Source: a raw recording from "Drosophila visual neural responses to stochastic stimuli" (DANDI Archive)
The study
The authors image motion-detection neurons in the optic lobe of living fruit flies viewing visual stimuli, and alter ion channel expression in single cell types to ask how input timing sets speed tuning. T4 (light edges) and T5 (dark edges) are direction-selective.

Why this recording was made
It is one of many. By its label it is a genetic control (female): the slo (potassium channel) RNAi transgene with no target cell type. T4 and T5 express GCaMP6f, brighter when calcium rises. Two-photon imaging, 930 nm. Left: fluorescence, fixed contrast. Right: dF/F against each pixel's 25th percentile, -37.3% (black) to +292.8% (white), so no change is dark grey. The clip covers 0 to 59.69 s, the first 780 of 12762 raw frames, 4 averaged per frame (about 0.31 s), at the stated 13 Hz; a 3 Hz header is taken as an error. Smoothing and averaging blur small or brief signals. Frames appear already motion-corrected, so black margins and jumps can be artefacts; stripes or uniform flicker are probably stray stimulus light. Stimulus identity and times, scale and orientation are not recorded. The clip was not chosen for its content.
Question for this clip: does fluorescence in the T4 and T5 neurons change over this minute, and if so where, when and for how long?

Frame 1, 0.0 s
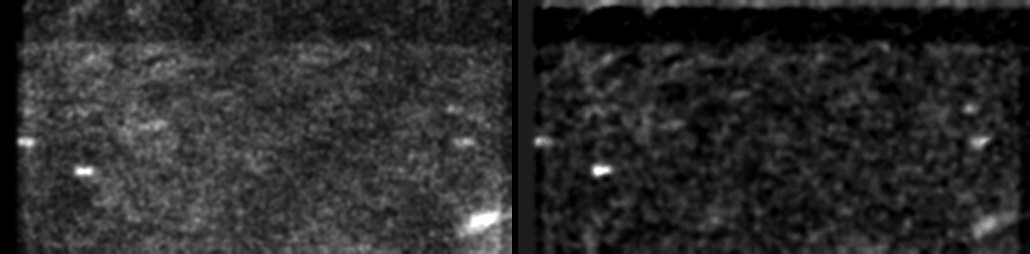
T4 and T5 are the fly's first strongly direction-selective neurons. From other work, T4 dendrites in the medulla compare light-edge signals from neighbouring points in visual space, T5 dendrites in the lobula do the same for dark edges, and both send axons to four lobula plate layers, each tuned to one direction. Depolarisation opens voltage-gated calcium channels, so GCaMP6f reports activity with a lag, since calcium must bind and then clear. The slo gene encodes a calcium-activated potassium channel that helps repolarise neurons. Here the RNAi has no target cell type, so slo should be near normal and the recording serves as a reference for how input timing sets speed tuning.

At the start, most of the labelled neuropil sits close to its resting calcium level, with dim, grainy fluorescence and little coherent dF/F. A few compact sites stand above their own baselines: the strongest is a small isolated spot, probably a terminal or neurite varicosity, with weaker ones near the opposite edge. The brightest patch, in the corner, has only a modest dF/F, so much of its brightness probably reflects dense indicator or high resting calcium. One frame cannot separate calcium events from tissue shifts; the dark upper band is probably a registration artefact.

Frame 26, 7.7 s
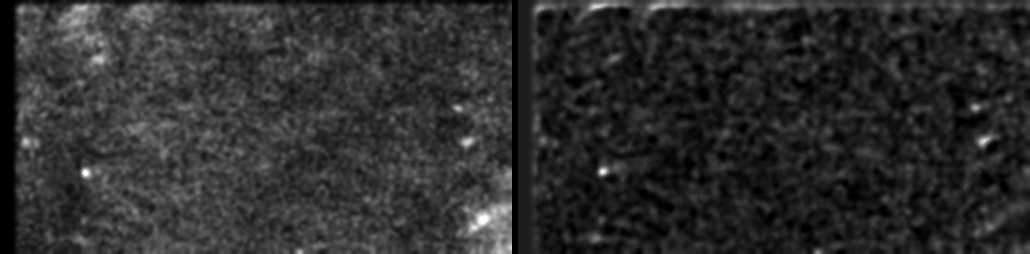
T4 and T5 show no shared calcium response over these 7.7 s. Most of the neuropil stays near its low baseline, with grainy flicker and no wave or patch rising together. Either no effective motion stimulus reached these neurons, or their responses were too small or brief to survive the averaging.

The compact sites persist. The isolated varicosity-like spot stays above baseline throughout, though it looks smaller and weaker by the end, and the pair near the opposite edge also holds. GCaMP6f normally decays within about a second, so a single calcium transient cannot explain this. Sustained or repeated calcium entry could, but so could a bright, steady structure sitting on pixels that it leaves later in the clip, which lowers their baseline. The spots' changing shapes and small displacements make that second reading plausible, so the earlier dF/F is weak evidence of activity. A short neurite-like streak near the upper edge varies similarly, probably as it shifts through the focal plane.

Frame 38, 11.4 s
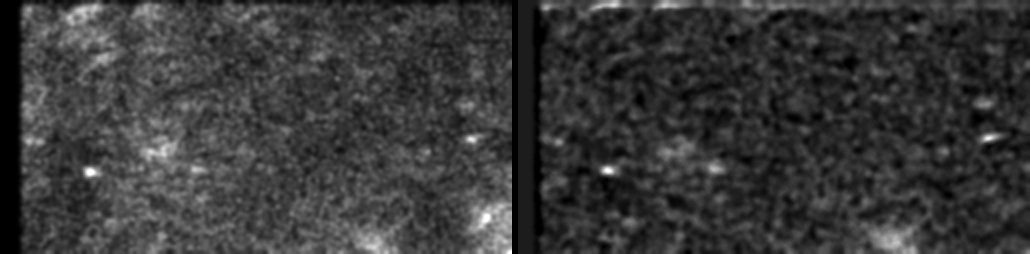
T4 and T5 begin the first calcium response of this clip, probably while the stimulus display is brightening. A faint focus appears at the lower edge at 11.1 s. By 11.4 s a diffuse patch and a compact spot beside it have lit up on the far side of the isolated varicosity from the tissue margin, and a second, broader patch has appeared near the lower edge. All were near baseline at 10.8 s, so the rise took at most about 0.6 s, fast enough for voltage-gated calcium entry reported by GCaMP6f. Patches this diffuse probably pool many fine neurites or terminals, perhaps from neighbouring columns. The known spots stay in focus and no bright structure lay nearby to slide in, so motion alone fits poorly. Whether the signal decays as calcium clears will be the test.

The whole field also brightens slowly from about 8 s, by some 15% at 11.4 s and alike in every region. That is probably stray display light added to the image, not calcium, and it hints at what the fly sees.

The isolated spot weakens and recovers repeatedly, often with a dark flank, which favours small movements of a steady structure.

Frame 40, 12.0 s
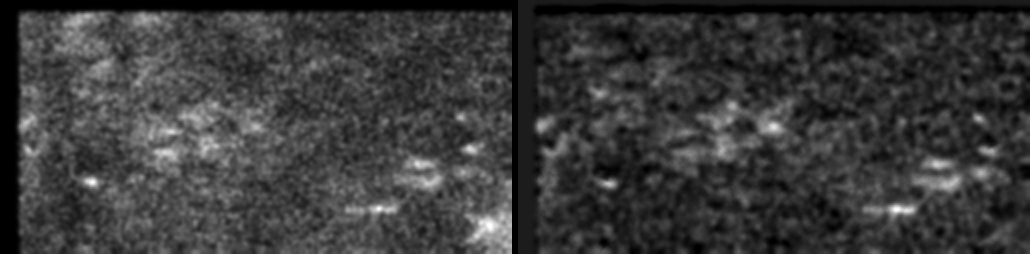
T4/T5 activity now spreads through the neuropil, which strengthens the reading of a calcium response. At 11.7 s the patch beyond the isolated varicosity brightens and a neighbour joins it, while the lower-edge signal gives way to a brighter cluster further into the tissue. By 12.0 s that cluster persists as a narrow band, new sites light up beyond it toward the paired spots, and the first patch has broken into several weaker foci reaching away from the margin.

The landmark spots move only slightly, and by 12.0 s in the opposite direction to the lower group's advance, so tissue shift cannot explain the spread, though it may sharpen or stretch individual foci. Different neurites are probably recruited in turn. Because T4/T5 are arranged retinotopically, an edge or bar crossing neighbouring columns would produce such a sequence, with two groups perhaps in different layers or neuropils; this is a guess without stimulus timing. The early lower-edge site has already faded, as a brief calcium transient should.

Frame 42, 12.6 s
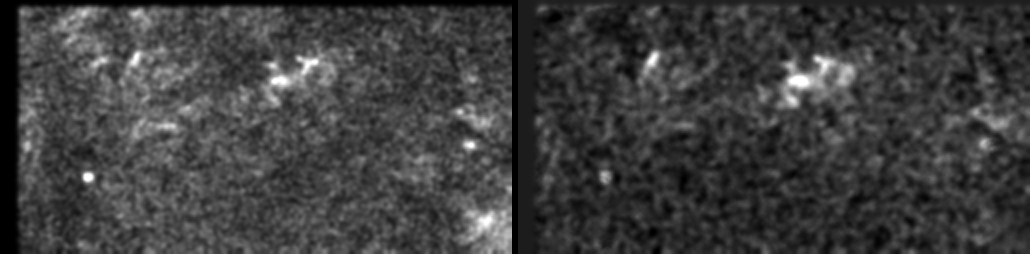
The T4/T5 response keeps moving toward the upper edge and recruits new neurites. By 12.3 s the group beyond the isolated varicosity is dim and diffuse, with its leading part farther from that spot. At 12.6 s a compact, branched cluster lights up farther along the same path, its core at the top of the dF/F scale, while the sites behind it fade. The cluster's branching suggests that a few arbors or terminals filled strongly with calcium, rather than many weakly.

The second group advances the same way but weakens: its narrow band is gone by 12.3 s, and by 12.6 s only faint signal is left beside the paired spots, nearer the upper edge. Loss within about a second fits calcium clearance and GCaMP6f decay.

The landmark spots shift far less than the active zones, so sequential recruitment of columns, probably by a moving feature that reaches both groups, remains the best reading. A short streak near the upper edge also brightens. It lies beside the streak that drifts through focus and was dark until about 12.0 s, so it may be a third, small set of responding neurites.

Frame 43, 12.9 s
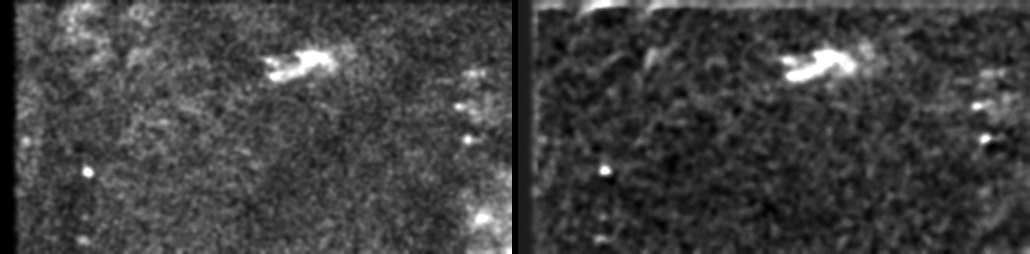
T4/T5 calcium keeps rising in the leading cluster, whose core doubles its fluorescence gain in 0.3 s. The separate branches of that cluster now form a nearly continuous bent band, with one small focus still apart. Most of the band is at the top of the dF/F scale, so its true peak is hidden. Its near end stays beside the earlier core while the side facing the paired spots gains most, with only faint signal beyond. This looks more like neighbouring neurites joining an active group than the whole group moving on. Overlapping drive to adjacent columns could do this, as could calcium filling the branches of a few arbors; the frames cannot separate these.

The isolated varicosity and paired spots shift together and brighten with dark flanks, which points to tissue movement. A slight focus change may sharpen the band, but probably does not create it, because its branches were already brightening at 12.6 s. The small streak that lit up near the upper edge fades.

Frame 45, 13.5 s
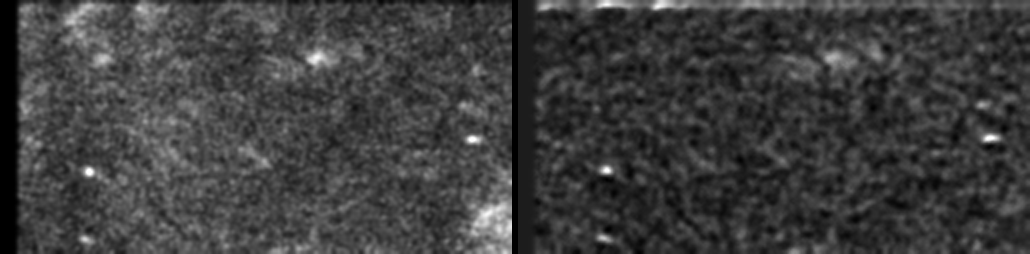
The T4/T5 cluster now loses its calcium signal, the fall expected of a brief response. By 13.2 s the branches nearer the isolated varicosity have dropped sharply while the core stays near the top of the scale, and a small focus on the side facing the paired spots brightens modestly. By 13.5 s the core has fallen to a little under half of its strongest recorded gain, with weak signal in that focus. Losing half within about 0.6 s is plausible for calcium extrusion and buffering followed by GCaMP6f unbinding once drive ends.

Fading in the same order as recruitment favours columns activated in turn over calcium simply filling one arbor, though brighter branches would also outlast dimmer ones. One paired spot blurs at 13.2 s but is sharp again at 13.5 s, when the cluster is fading, so defocus alone does not explain the decline. The sequence has lasted about 2.4 s from 11.1 s, with no new group clearly taking over.

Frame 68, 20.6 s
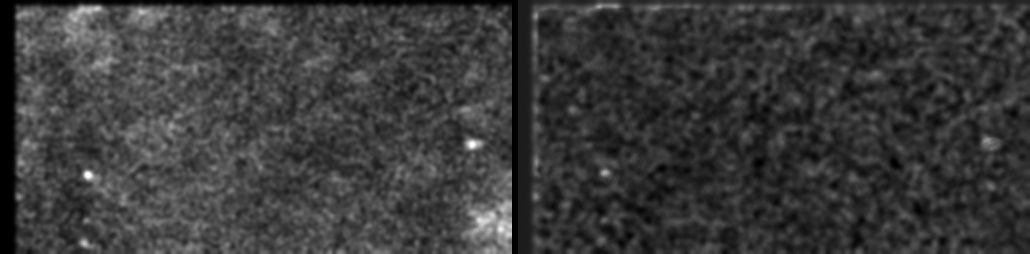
T4 and T5 return to rest, and no second response appears up to 20.6 s. The last active cluster falls to about a tenth of its peak by 13.8 s and into the grain soon after, so the whole response lasted about 2.5 to 3 s from 11.1 s.

The field nevertheless stays about 20% brighter than before the response. This step began about 3 s before any neurite lit up, holds almost flat for several seconds, and adds the same absolute amount to dim neuropil and to the brightest structures. Lasting calcium entry would scale with the labelled neurites, so stray light from a display that stays bright is the better reading. If so, the neurons answered the change, probably a light edge crossing, and fell silent under steady light, as motion detectors should.

The landmark spots behave differently. At 20.6 s the isolated varicosity and the brighter paired spot remain bright in raw fluorescence, yet their dF/F has almost vanished, whereas at 19.4 s, slightly displaced, both were strong. This supports steady, bright structures moving across pixels with different baselines, and weakens the case for sustained calcium entry there.

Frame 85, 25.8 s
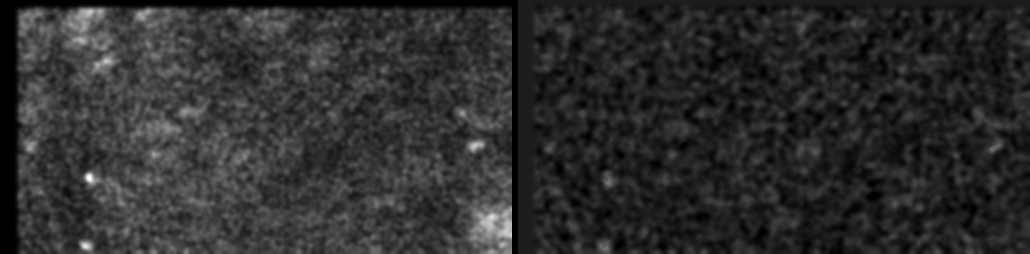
T4 and T5 produce a weak, brief calcium response from 23.7 to 24.3 s, while the stray light is falling. Two faint patches, on the upper side of the isolated varicosity and farther from the margin, appear at 23.7 s. By 24.0 s the one nearer the upper edge has strengthened into an elongated focus and the other has faded. The focus holds at 24.3 s and is only a trace at 24.6 s, so the event lasted about a second, which suits GCaMP6f. It is much weaker than the 12.9 s band and covers few neurites, but it shifts toward the upper edge, as the first response did.

The field-wide background drops from its plateau after about 20 s and is back near its earlier low level by 25.8 s. A dimming display could carry a dark edge, which would drive T5; that is a guess, since both cell types carry the same indicator.

A faint streak remains near this site in raw fluorescence at 25.8 s, so a neurite passing through focus may contribute. The landmarks' dF/F flickers with small displacements, consistent with movement.

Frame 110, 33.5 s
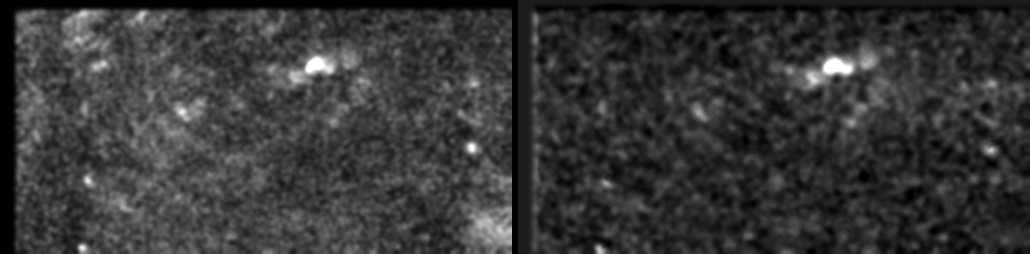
T4 and T5 produce a second strong calcium response at 33.5 s, as the stray light jumps up again. A compact group of neurites or terminals toward the upper edge, roughly midway between the isolated varicosity and the paired spots, goes from the grain to the top of the dF/F scale within 0.3 s, so its true peak is hidden. Weaker foci flank it on both sides, and a faint, broken trail extends away from the upper edge, so several neurites or branches are probably active together.

A weak, diffuse group on the upper side of the isolated varicosity rises first, at 32.9 to 33.2 s. It lies where the 24.0 s focus was, a site that also flickered faintly at 28.6 to 28.9 s; a streak there drifts through focus, so those small rises are uncertain. The neuropil was otherwise at rest from 25.8 s.

The landmark spots shift only slightly and no comparably bright structure lay near the main group, so movement fits poorly, although the dimmer isolated varicosity suggests some focus change. The background was low and flat from about 26 to 31 s and climbs steeply in the second before the response, so a visual drive, probably another light edge, is likelier than spontaneous activity. Decay and any spread are still to be tested.

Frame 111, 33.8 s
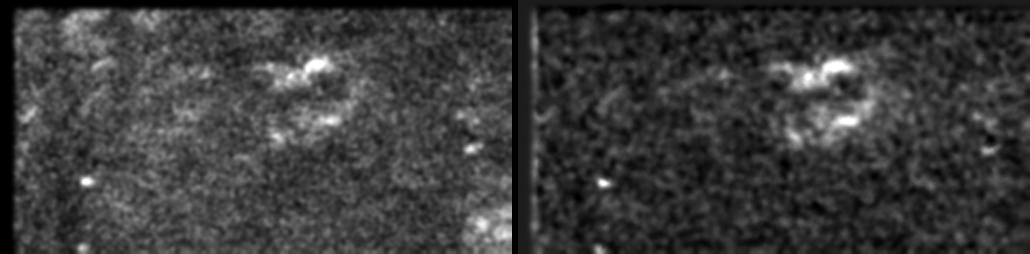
The T4/T5 response spreads within about 0.3 s, so it is not confined to the first group. The core near the upper edge stays at the top of the dF/F scale, though its saturated area is smaller. The neurites flanking one side of it strengthen into a continuous band, while the focus on the other side fades. Deeper in the neuropil, part of the faint trail seen at 33.5 s now rises to the top of the scale, and weaker foci extend alongside it, making a second active row roughly parallel to the first with a quiet strip between.

The landmark spots change brightness, so focus probably shifts a little, but they move far less than the distance between the rows. Calcium entry into more neurites therefore fits better than movement. The two rows may be different layers or arbors driven by one visual feature, echoing the two groups at 11 to 13 s, but spontaneous activity remains possible.

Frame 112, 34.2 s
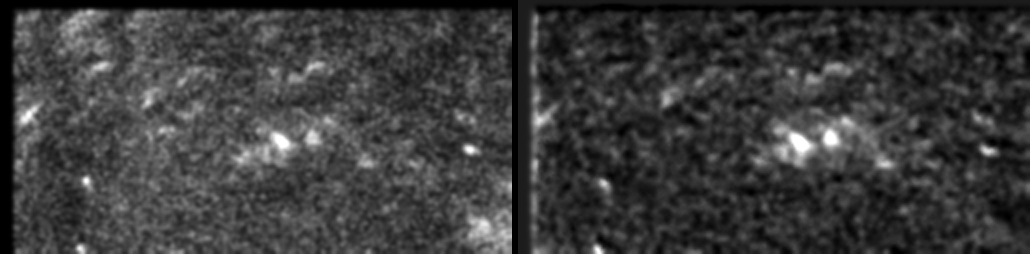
T4/T5 calcium activity passes from the upper row of neurites to the deeper one, which answers part of the earlier test: the response both decays and spreads. The upper row falls from the top of the dF/F scale to a weak remnant in about 0.3 s, keeping its bent outline in place. That is quick but plausible for GCaMP6f if calcium entry had already stopped.

In the deeper row, the site that was brightest at 33.8 s also fades, while a previously weak focus and a barely active one beside it reach the top of the scale. Another small focus appears toward the paired spots. The active zone has therefore advanced away from the upper edge since 33.5 s, the reverse of the first response, probably as successive columns are driven by a feature moving the other way, although staggered activity in different arbors remains possible.

The landmark spots barely move. The isolated varicosity dims in dF/F, so a focus change may exaggerate the upper row's loss. A streak at the margin beyond it sharpens; it also brightened at 11.7 s, so it may belong to responding neurites rather than mark focus alone.

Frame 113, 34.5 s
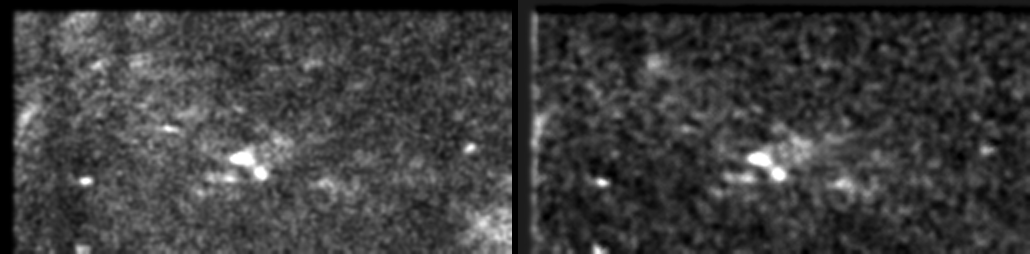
T4/T5 calcium activity keeps moving away from the upper edge and toward the side of the isolated varicosity, now reaching a third set of neurites since 33.5 s. The two foci that were at the top of the dF/F scale at 34.2 s drop to a diffuse, moderate haze in about 0.3 s. Beyond them, a site that was weakly active and another that was barely above the grain both reach the top of the scale. A weaker group on the side of the paired spots advances in parallel toward the lower edge. The upper row is now lost in the grain.

Weak sites brighten just before the strong front arrives and leave a fading tail, as expected when neighbouring columns are driven in turn and GCaMP6f lags behind. The landmark spots hardly move sideways, so tissue shift cannot carry the front this far. This strengthens the moving-feature reading.

The streak at the margin beyond the isolated varicosity blurs while another sharpens in raw fluorescence with little dF/F, so focus probably changes too, and could exaggerate individual foci.

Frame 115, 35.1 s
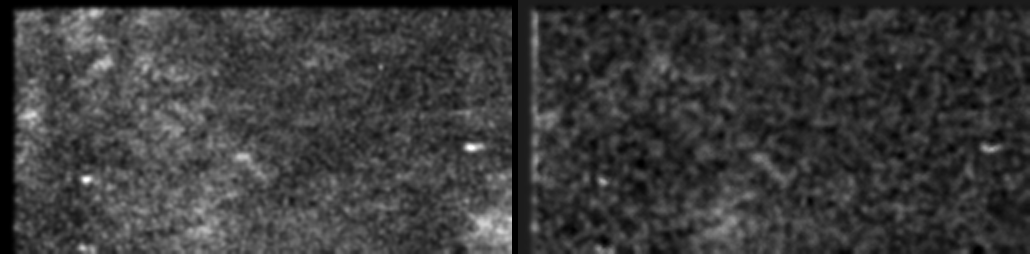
T4/T5 calcium collapses behind a front that takes one last step to the lower edge. At 34.8 s the trailing haze has already cleared and the two strongest foci are smaller, the one farther from the isolated varicosity fading more, while small foci brighten ahead of them. By 35.1 s only a faint bent trace joins the sites of the two strongest foci, perhaps residual calcium in a neurite linking them. A broad, diffuse patch near the lower edge, beyond the front, has meanwhile risen clearly above the grain. It lies on the line of travel, so it is probably the next columns responding, although out-of-focus neuropil may blur it. From 33.5 s the response has lasted about 1.6 s and has crossed the neuropil in the opposite direction to the first.

Most of the loss in the strong foci takes about 0.3 s, which is fast for GCaMP6f. Calcium entry had probably stopped and clearance was under way, but a focus shift may exaggerate the drop: the brighter paired spot stretches and the isolated varicosity weakens in dF/F.

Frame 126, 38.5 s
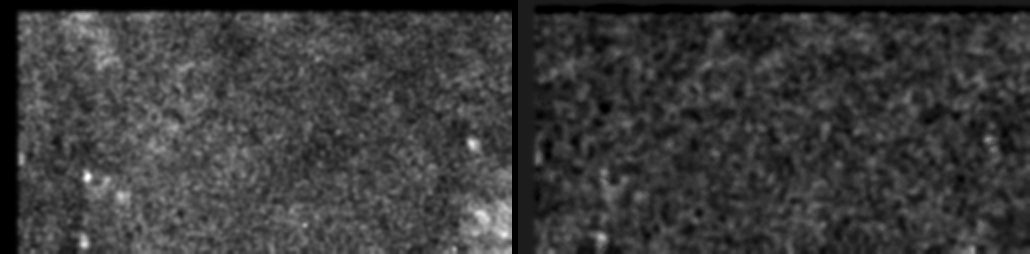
T4 and T5 return to rest, and no new response appears up to 38.5 s. The bent trace and the patch near the lower edge are lost in the grain by 35.4 s, while the landmark spots stay sharp, so calcium clearance fits better than a large focus loss. The patch was the last step of the front, or the last in view, since it lay at the edge of the imaged field. Counting from the weak group at 32.9 s, the whole second response lasted about 2.5 s, close to the first.

As after the first response, the field stays about 20% brighter than before it, dipping slightly at 35.7 s and then levelling by 38.5 s. A rise shared by all regions is again better explained by stray light from a brightened display than by calcium.

At 38.5 s, small foci appear beside the isolated varicosity in raw fluorescence, but with only weak dF/F. The brighter paired spot changes shape and the image shifts at the same moment, so neurites moving into focus are more likely than calcium entry.

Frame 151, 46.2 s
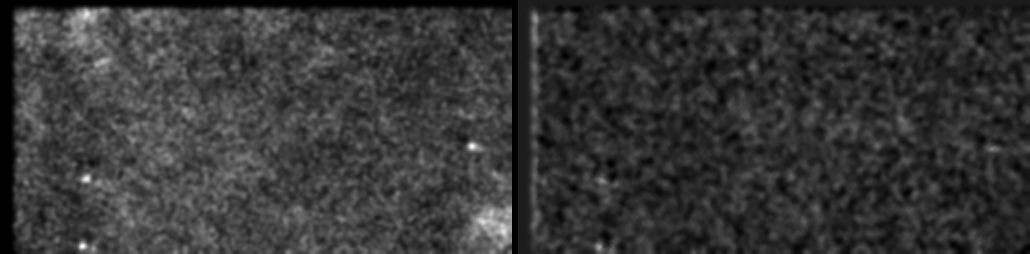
T4 and T5 stay at rest from 38.5 to 46.2 s: no patch or row of neurites rises above the grain, and nothing spreads as it did near 12 and 34 s. Calcium therefore stays near baseline for about 10 s after the second response cleared. The stray-light background holds on its bright plateau until about 45 s and then begins to fall, so these neurons are silent under what is probably steady light, as expected of cells that need moving contrast.

The isolated varicosity jumps in dF/F at 40.9 s and is weak again by 42.5 s. That timing would suit a local calcium transient, but the brighter paired spot across the field brightens at the same moment, and both structures are bright in raw fluorescence at other times with little dF/F. A shared shift in position or focus is more likely. The small foci beside the isolated varicosity at 38.5 s are gone by 39.7 s, which fits neurites leaving focus, although this timing alone cannot exclude calcium decay.

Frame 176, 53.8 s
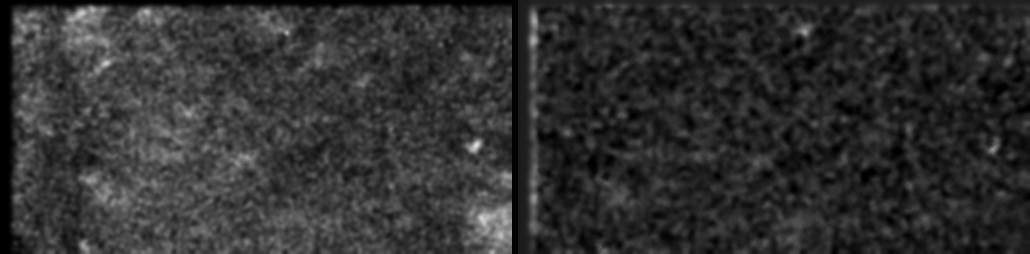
T4 and T5 produce another weak, travelling calcium response at 46.5 to 47.4 s, while the stray light falls. A diffuse patch on the side of the paired spots rises at 46.5 s, and at 46.8 s it is joined by a second focus nearer the isolated varicosity. By 47.1 to 47.4 s only faint signal remains, closer to the lower edge, and it is gone by 47.7 s. The patches reach roughly a third of the gain seen near 34 s, but lie on sites used at 34.5 to 34.8 s and move the same way. The image shifts at 46.5 s, yet the signal is strongest at 46.8 s with the landmarks sharp, so movement alone fits poorly. The background falls between about 45 and 50 s, so a dark edge driving T5 is possible, as at 24 s.

A forked, neurite-like structure appears beside the isolated varicosity from 47.7 s. The brighter paired spot doubles at 48.6 s, so the imaged plane probably shifted. A remnant of the fork remains in raw fluorescence to 53.8 s, too long for one GCaMP6f transient, while the isolated varicosity blurs, which supports a neurite moving through focus.

At 53.8 s a small focus near the upper edge rises for one frame. It could be a weak local transient, but the brighter paired spot changes shape simultaneously, so movement is equally possible.

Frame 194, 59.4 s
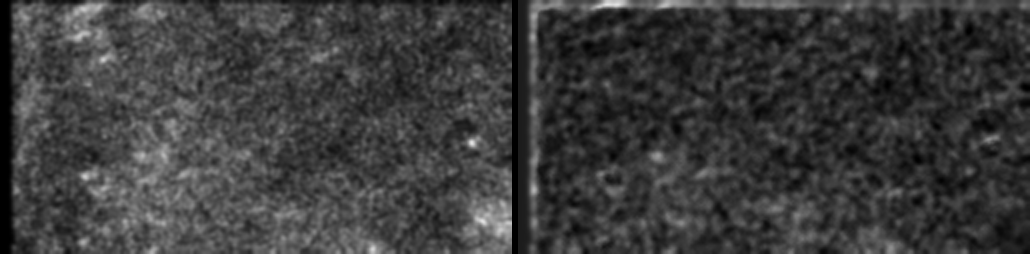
T4 and T5 stay near rest until 58.8 s, then begin a new response at the lower edge. At 59.1 s weak, diffuse patches rise there in two places. At 59.4 s the one nearer the isolated varicosity has moved farther from that edge as a small focus with faint haze, while new signal lies at the lower edge below the other. The image shifts at 59.4 s, but the patches were already present, so movement alone fits poorly. The first response also started at the lower edge and moved this way, 48 s earlier, and the stray light has again been rising, since about 56 s.

The second strong response began about 22 s after the first, yet nothing comparable appears around 55.6 s, when the background was still low. The responses therefore follow the brightening rather than a fixed 22 s interval.

The focus seen near the upper edge at 53.8 s is gone in the next frame, which fits a brief transient or a shift. The structure beside the isolated varicosity keeps changing shape with dark flanks, as a bright neurite moving across its own baseline would.

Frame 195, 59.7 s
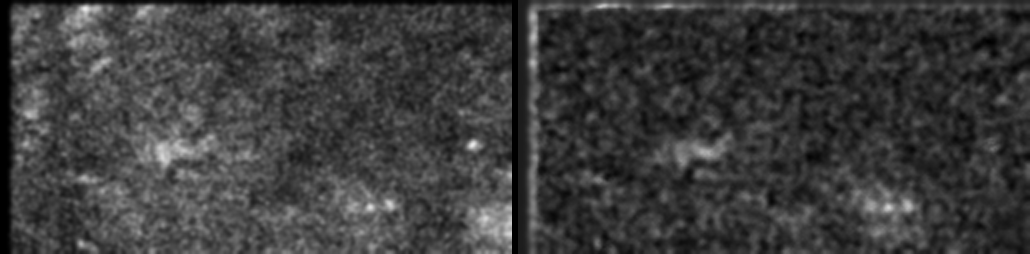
T4 and T5 are in a third spreading calcium response as the clip closes, and it repeats the opening of the first. The weak focus and haze seen at 59.4 s give way to a bent band of neurites farther from the tissue margin, while a separate patch with three compact foci lies toward the paired spots, a little above the lower edge. Both groups lie almost where the two groups of the first response were at 11.7 s, 48.0 s earlier, and both have been moving away from the lower edge since 59.1 s. The brighter paired spot barely moves and loses dF/F, so sideways shift cannot explain two distant groups brightening together, although a focus change may sharpen them.

The same neurites lighting in the same order, during another rise in stray light, fits columns driven again by the same kind of moving feature, probably a light edge, better than spontaneous activity. Both groups remain below the top of the dF/F scale, so the response may still be building. It began about 26 s after the second, but its peak, full path and decay are not recorded.

